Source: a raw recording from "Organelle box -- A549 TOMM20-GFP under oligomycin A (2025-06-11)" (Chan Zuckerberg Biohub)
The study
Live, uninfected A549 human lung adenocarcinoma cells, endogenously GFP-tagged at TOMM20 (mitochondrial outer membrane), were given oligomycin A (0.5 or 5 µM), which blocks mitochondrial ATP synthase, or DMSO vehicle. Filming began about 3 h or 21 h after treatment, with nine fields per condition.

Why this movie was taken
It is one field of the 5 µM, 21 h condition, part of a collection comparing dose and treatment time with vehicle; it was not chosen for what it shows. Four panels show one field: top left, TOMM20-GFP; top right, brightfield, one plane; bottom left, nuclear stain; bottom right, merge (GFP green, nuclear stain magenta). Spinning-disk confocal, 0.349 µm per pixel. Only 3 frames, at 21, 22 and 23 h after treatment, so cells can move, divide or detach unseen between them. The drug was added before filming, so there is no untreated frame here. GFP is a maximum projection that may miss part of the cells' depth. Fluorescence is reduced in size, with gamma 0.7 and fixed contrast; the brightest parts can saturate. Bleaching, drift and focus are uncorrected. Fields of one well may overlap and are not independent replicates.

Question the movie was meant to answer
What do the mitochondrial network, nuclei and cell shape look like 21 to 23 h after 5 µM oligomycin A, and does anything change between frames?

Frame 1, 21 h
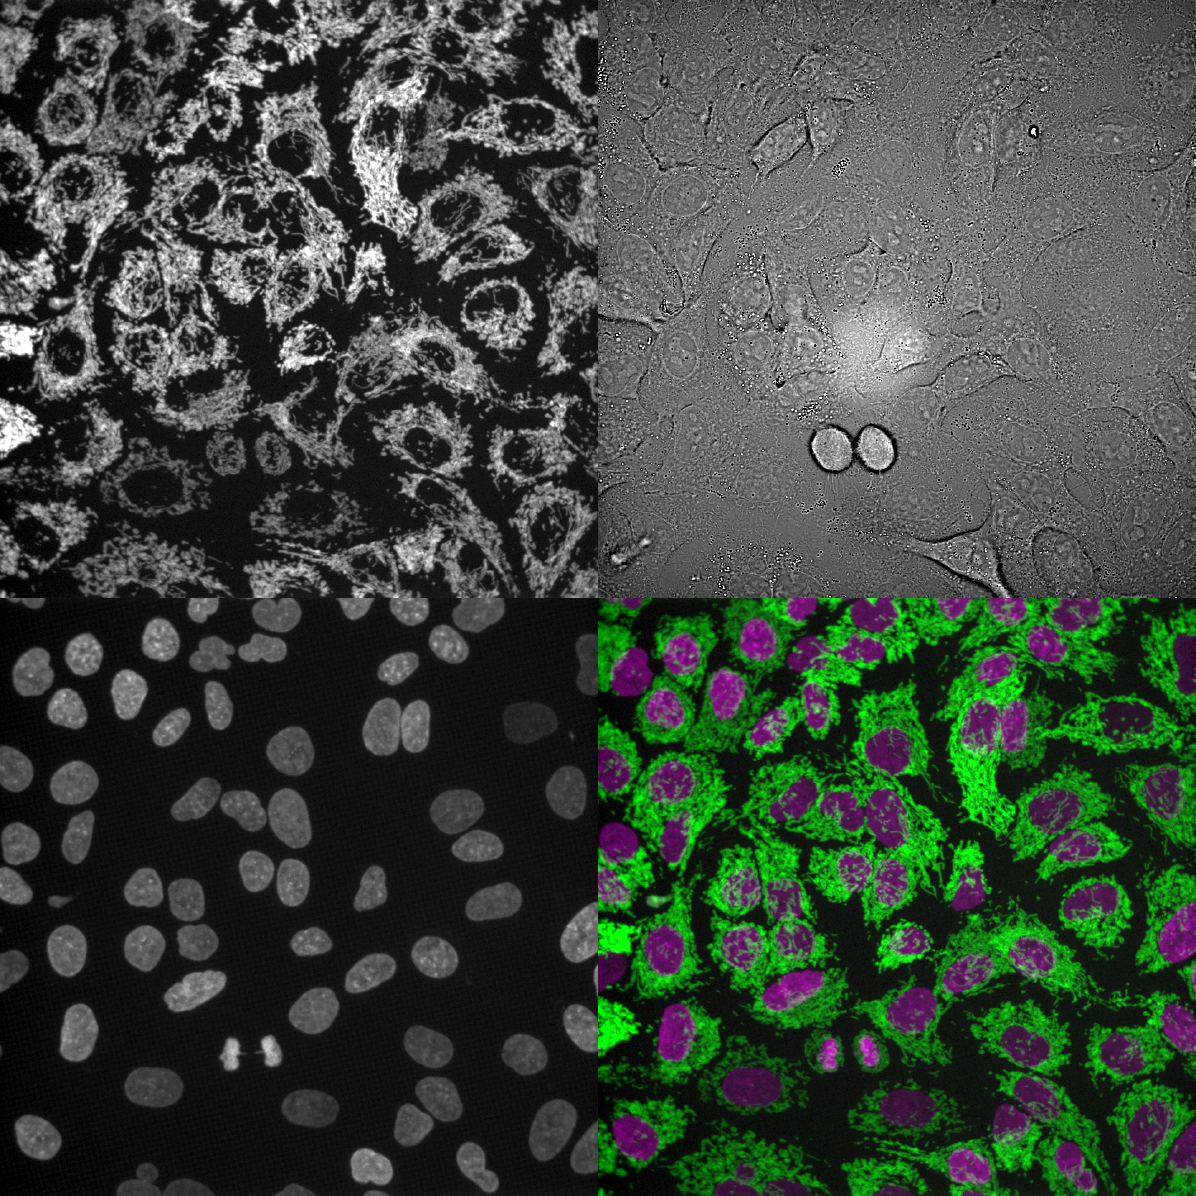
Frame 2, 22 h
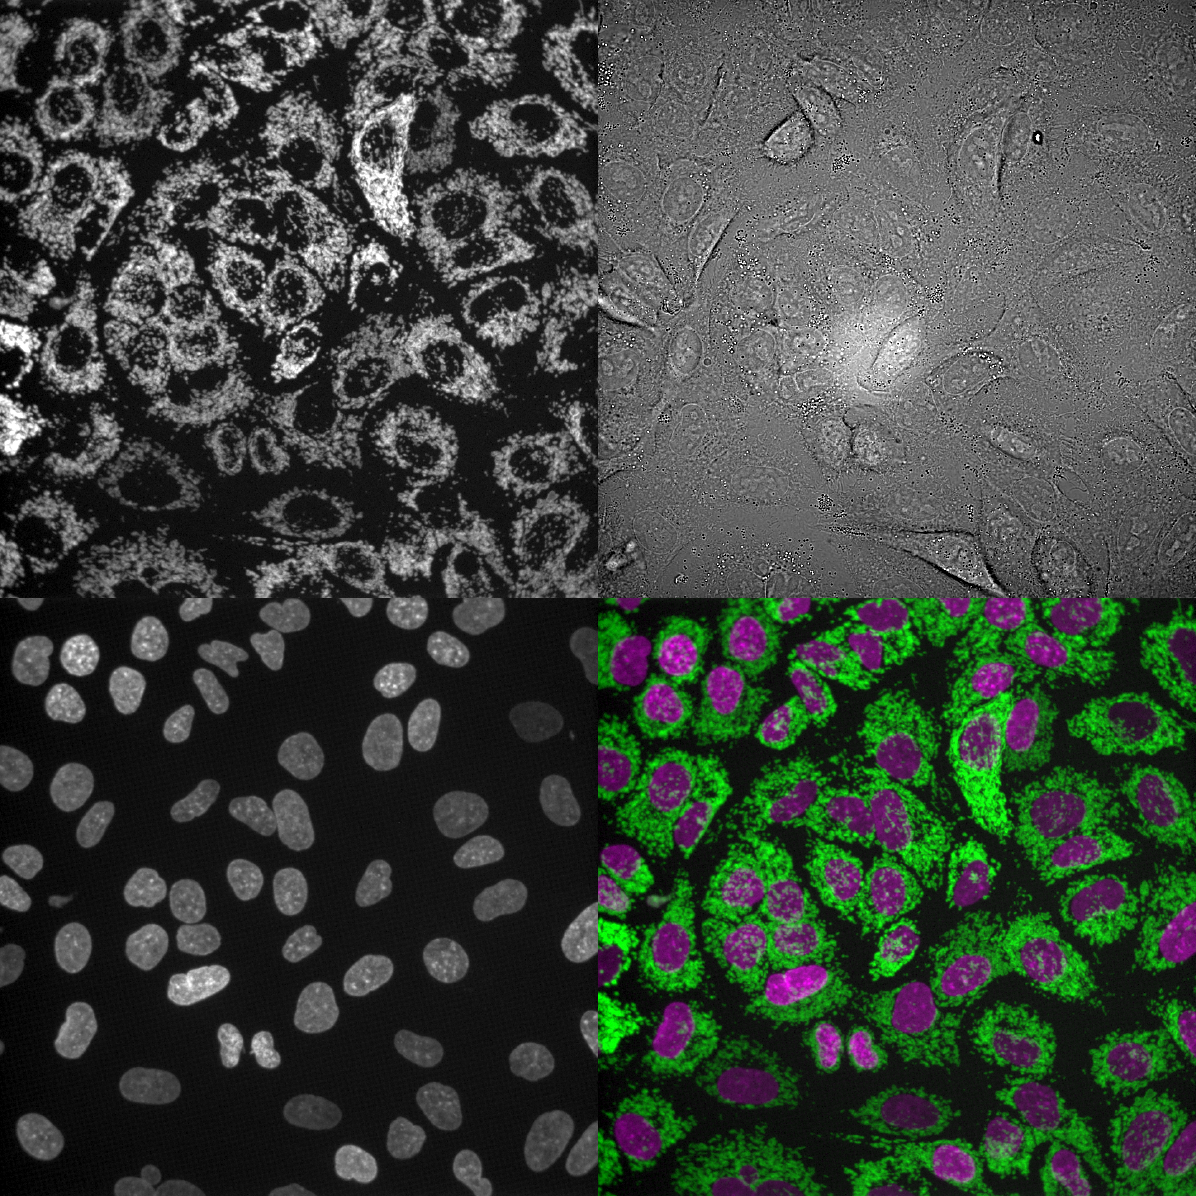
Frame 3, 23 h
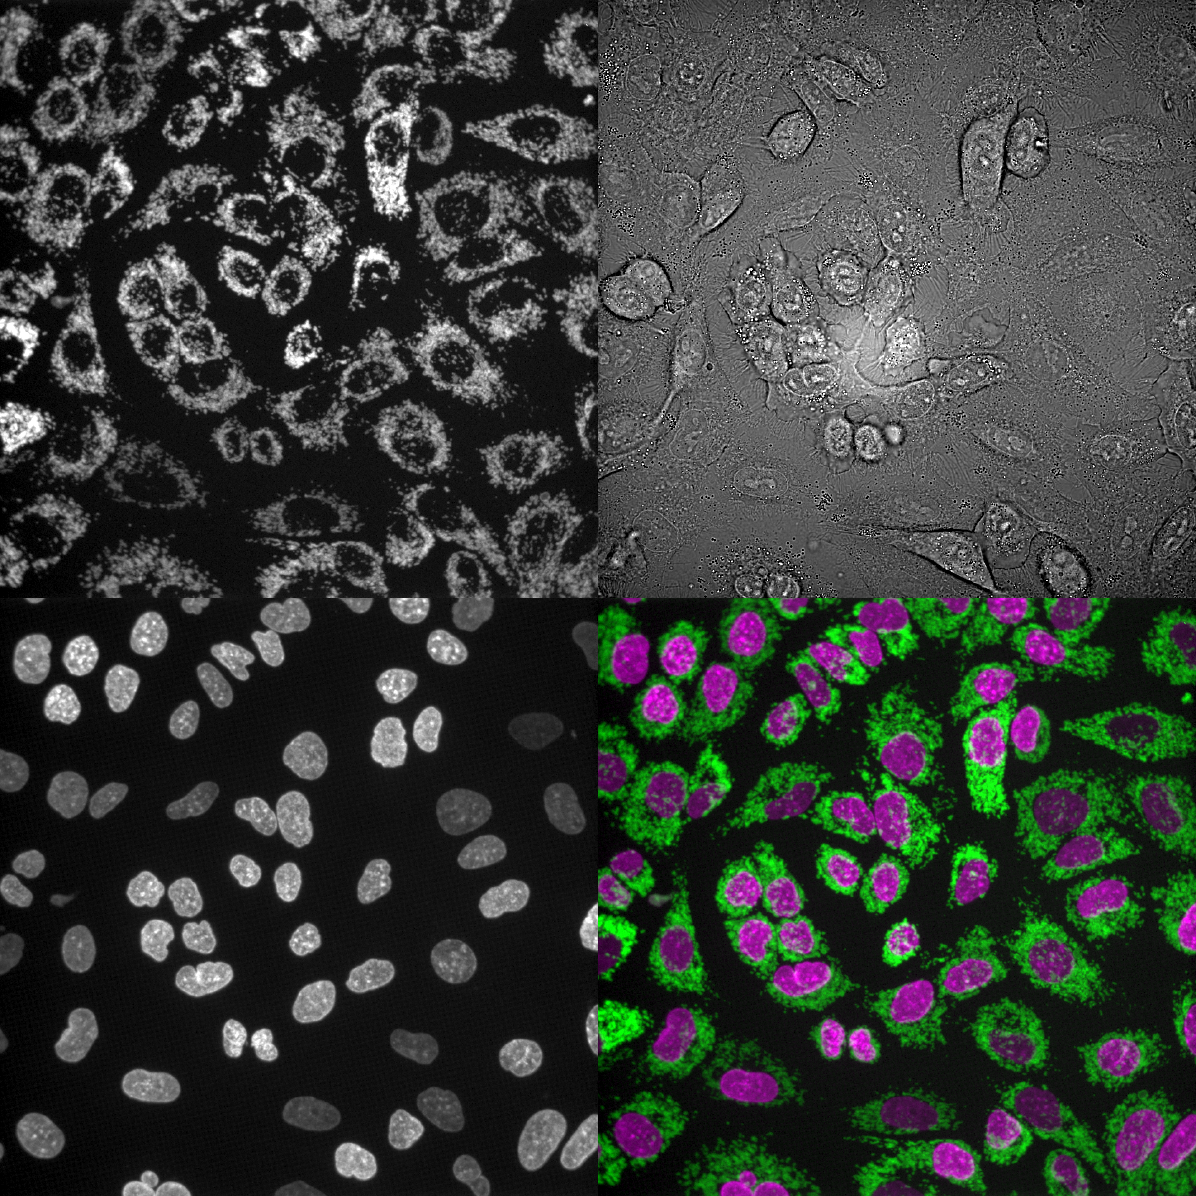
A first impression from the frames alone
Thread-like networks after 21 h of ATP-synthase block, lost within one hour of filming and not rebuilt. Seen: TOMM20-GFP outlines threads at 21 h, short rods and dots in most cells at 22 h, and still granules at 23 h, including in cells that stay spread. From the notes: a 5 µM field is already granular in its first frame at 3 h, and a vehicle field shortens during filming too. Inference: cells may first adapt to oligomycin and rebuild networks, then undergo a second, filming-related fragmentation. If so, they keep or regain fusion without forward ATP-synthase activity. Drug loss by efflux or serum binding could also explain the intact networks at 21 h.

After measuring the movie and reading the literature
Thread-like mitochondria after 21 h oligomycin, fragmenting while filmed
In three of three fields of lung cancer cells given an ATP-synthase blocker 21 hours earlier, mitochondria began thread-like, as in vehicle cells, and broke into short pieces within an hour of filming; both vehicle fields also lost threads, one more slowly, so filming or handling probably contributes, while recovery from an earlier granular state is suggested by one field only and is untested.

Blocking ATP synthase is reported to cleave OPA1 and fragment mitochondria, so threads after 21 h at 5 µM are worth checking. The deciding tests cannot be run here: there are no unfilmed wells, no respiration or OPA1 data, and no field followed from 3 to 21 h.

What is seen. TOMM20-GFP shows threads at 21 h, then rods and dots. Coherence falls in 88% of 58 matched cells in the first hour and does not return; cells that stay spread lose as much. Blur raises coherence, so defocus does not give this, though it could give the hour-1 drop in aspect ratio and length. Frame 3 is softer. The images are maximum projections, which merge threads in thick, rounded cells; that limits frame 3 most. Gamma and contrast are fixed, and saturation is small. Added noise was not simulated.

The loss is not specific to oligomycin. It occurs in 6 of 6 fields that began thread-like, including 2 of 2 vehicle fields. It is uneven: hour-1 coherence falls clearly in 5 of 6, aspect ratio in 3 of 6, and vehicle at 21 h declines only by frame 3. Filming or handling probably contributes, but light is untested. Brighter nuclear stain did not go with greater loss; where the relation was clear it ran the other way.

The first frame is the more interesting half. Three of three treated 21 h fields match vehicle (coherence 0.450-0.464 against 0.457), whereas the one 5 µM field at 3 h is already granular (0.395) and is the sharpest image. Vehicle and 0.5 µM at 3 h are thread-like. This fits early, dose-dependent fragmentation and later recovery, but compares different wells and rests on one granular field. The record mentions four imaging rounds from about 3 or 20 h, so frame 1 may not be the first exposure.

Whether the enzyme is still blocked at 21 h is unknown. Treated 21 h fields lose coherence faster than the single vehicle field in hour 1, significantly in 2 of 3; by frame 3 only 1 of 3 differs, and aspect ratio does not support it for 0.5 µM. HepG2 data suggest high doses persist.

The nearest paper opened, PMC10247858, reports fragmented HepG2 mitochondria after 24 h; SH-SY5Y is similar, and fibroblasts fragment partially after OPA1 cleavage at 4 h. What is left as new is A549 looking like vehicle at 21 h. Deciding test: unfilmed wells from 3 to 21 h, oligomycin-sensitive respiration and OPA1 blots at 21 h, and fresh drug at 20 h.

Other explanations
1. Drug loss by 21 h (30%). For: networks equal vehicle in 3 of 3 treated 21 h fields; HepG2 modelling needed oligomycin decay. Against: that paper measured limited decay at high dose, and above 1 µM potential stayed raised throughout imaging.

2. Adaptation with block in place (20%). For: hour-1 coherence loss is larger in treated 21 h fields (-0.032, -0.027, -0.046; DMSO 21 h -0.008), significant in 2 of 3 (p 0.011, 0.14, 0.003). Against: by frame 3 only 1 of 3 (p 0.37, 0.95, 0.038); in cells that stay spread the gap narrows (-0.033, -0.022, -0.048 against -0.017); AR f1->f2 does not separate 0.5 µM 21 h (-0.03) from DMSO 21 h (+0.01); at 3 h, 0.5 µM does not differ from DMSO in hour 1 (p 0.37) but does by frame 3 (p 0.020). One DMSO 21 h field, unequal density, and cells of one field treated as independent.

3. No recovery: the 5 µM 3 h well differed in preparation, scan order or exposure (40%). For: one field, one well; the record gives four imaging rounds from about 3 or 20 h, the movies three from 3 or 21 h, so frame 1 may not be the first exposure. Against: DMSO and 0.5 µM at 3 h begin thread-like.

4. Granular cells detached, leaving thread-like survivors (10%). Against: both 5 µM 21 h fields are dense (69 and 41 nuclei; DMSO 21 h 27), though seeding is unknown.

5. Defocus, noise or projection alone produces the loss: unlikely for f1->f2, a contributor at frame 3.

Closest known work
Nearest: PMC10247858 (opened, passages read): HepG2, oligomycin range including 5 µM, 24 h; more fragmented mitochondria, raised membrane potential, OPA1 cleavage. Same drug, dose and similar time; opposite late outcome. Differs in cell line and MitoTracker instead of TOMM20-GFP. Left as new: A549 looking like vehicle at 21 h.

PMC7914502 (opened, passages read): SH-SY5Y, 3 µM, 24 h; fragmentation, less with PA200 knockdown, which also raises glycolysis.

PMC11089353 (opened, passages read): fibroblasts; oligomycin alone gives L-OPA1 cleavage at 4 h preceding partial fragmentation. Matches the early granular state; no late recovery in passages read.

PMC8416757 (opened, passages read): HepG2 membrane potential; up to 1 µM it rises then falls after 4-6 h, above that it stays high. Concerns persistence, not morphology.

PMC11853634 (opened, passages read): phototoxic pearl-necklace mitochondria in dye-stained fibroblasts; similar proposed cause, different shape and timescale.

PMC11567556 (opened, passages read): light dose alters mitochondrial gene expression in organoids; no morphology match seen.

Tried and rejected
Whole-field skeleton metrics: crowded threads merge, so branch and component values do not fall steadily and several rise again at frame 3; replaced by per-cell measures. AR and coherence disagree in places: 0.5 µM 21 h (AR flat, coherence down) and DMSO 3 h f1->f3 (AR down, coherence interval includes zero). Defocus as sole cause of f1->f2 rejected on coherence, not on AR or length. Drift and repeated frames rejected for the main movie. Brighter nuclear stain predicting greater loss: not found, opposite sign where clearest. Not run: added-noise simulation. Searches for transient fragmentation with refusion and light-induced fragmentation gave no direct match.

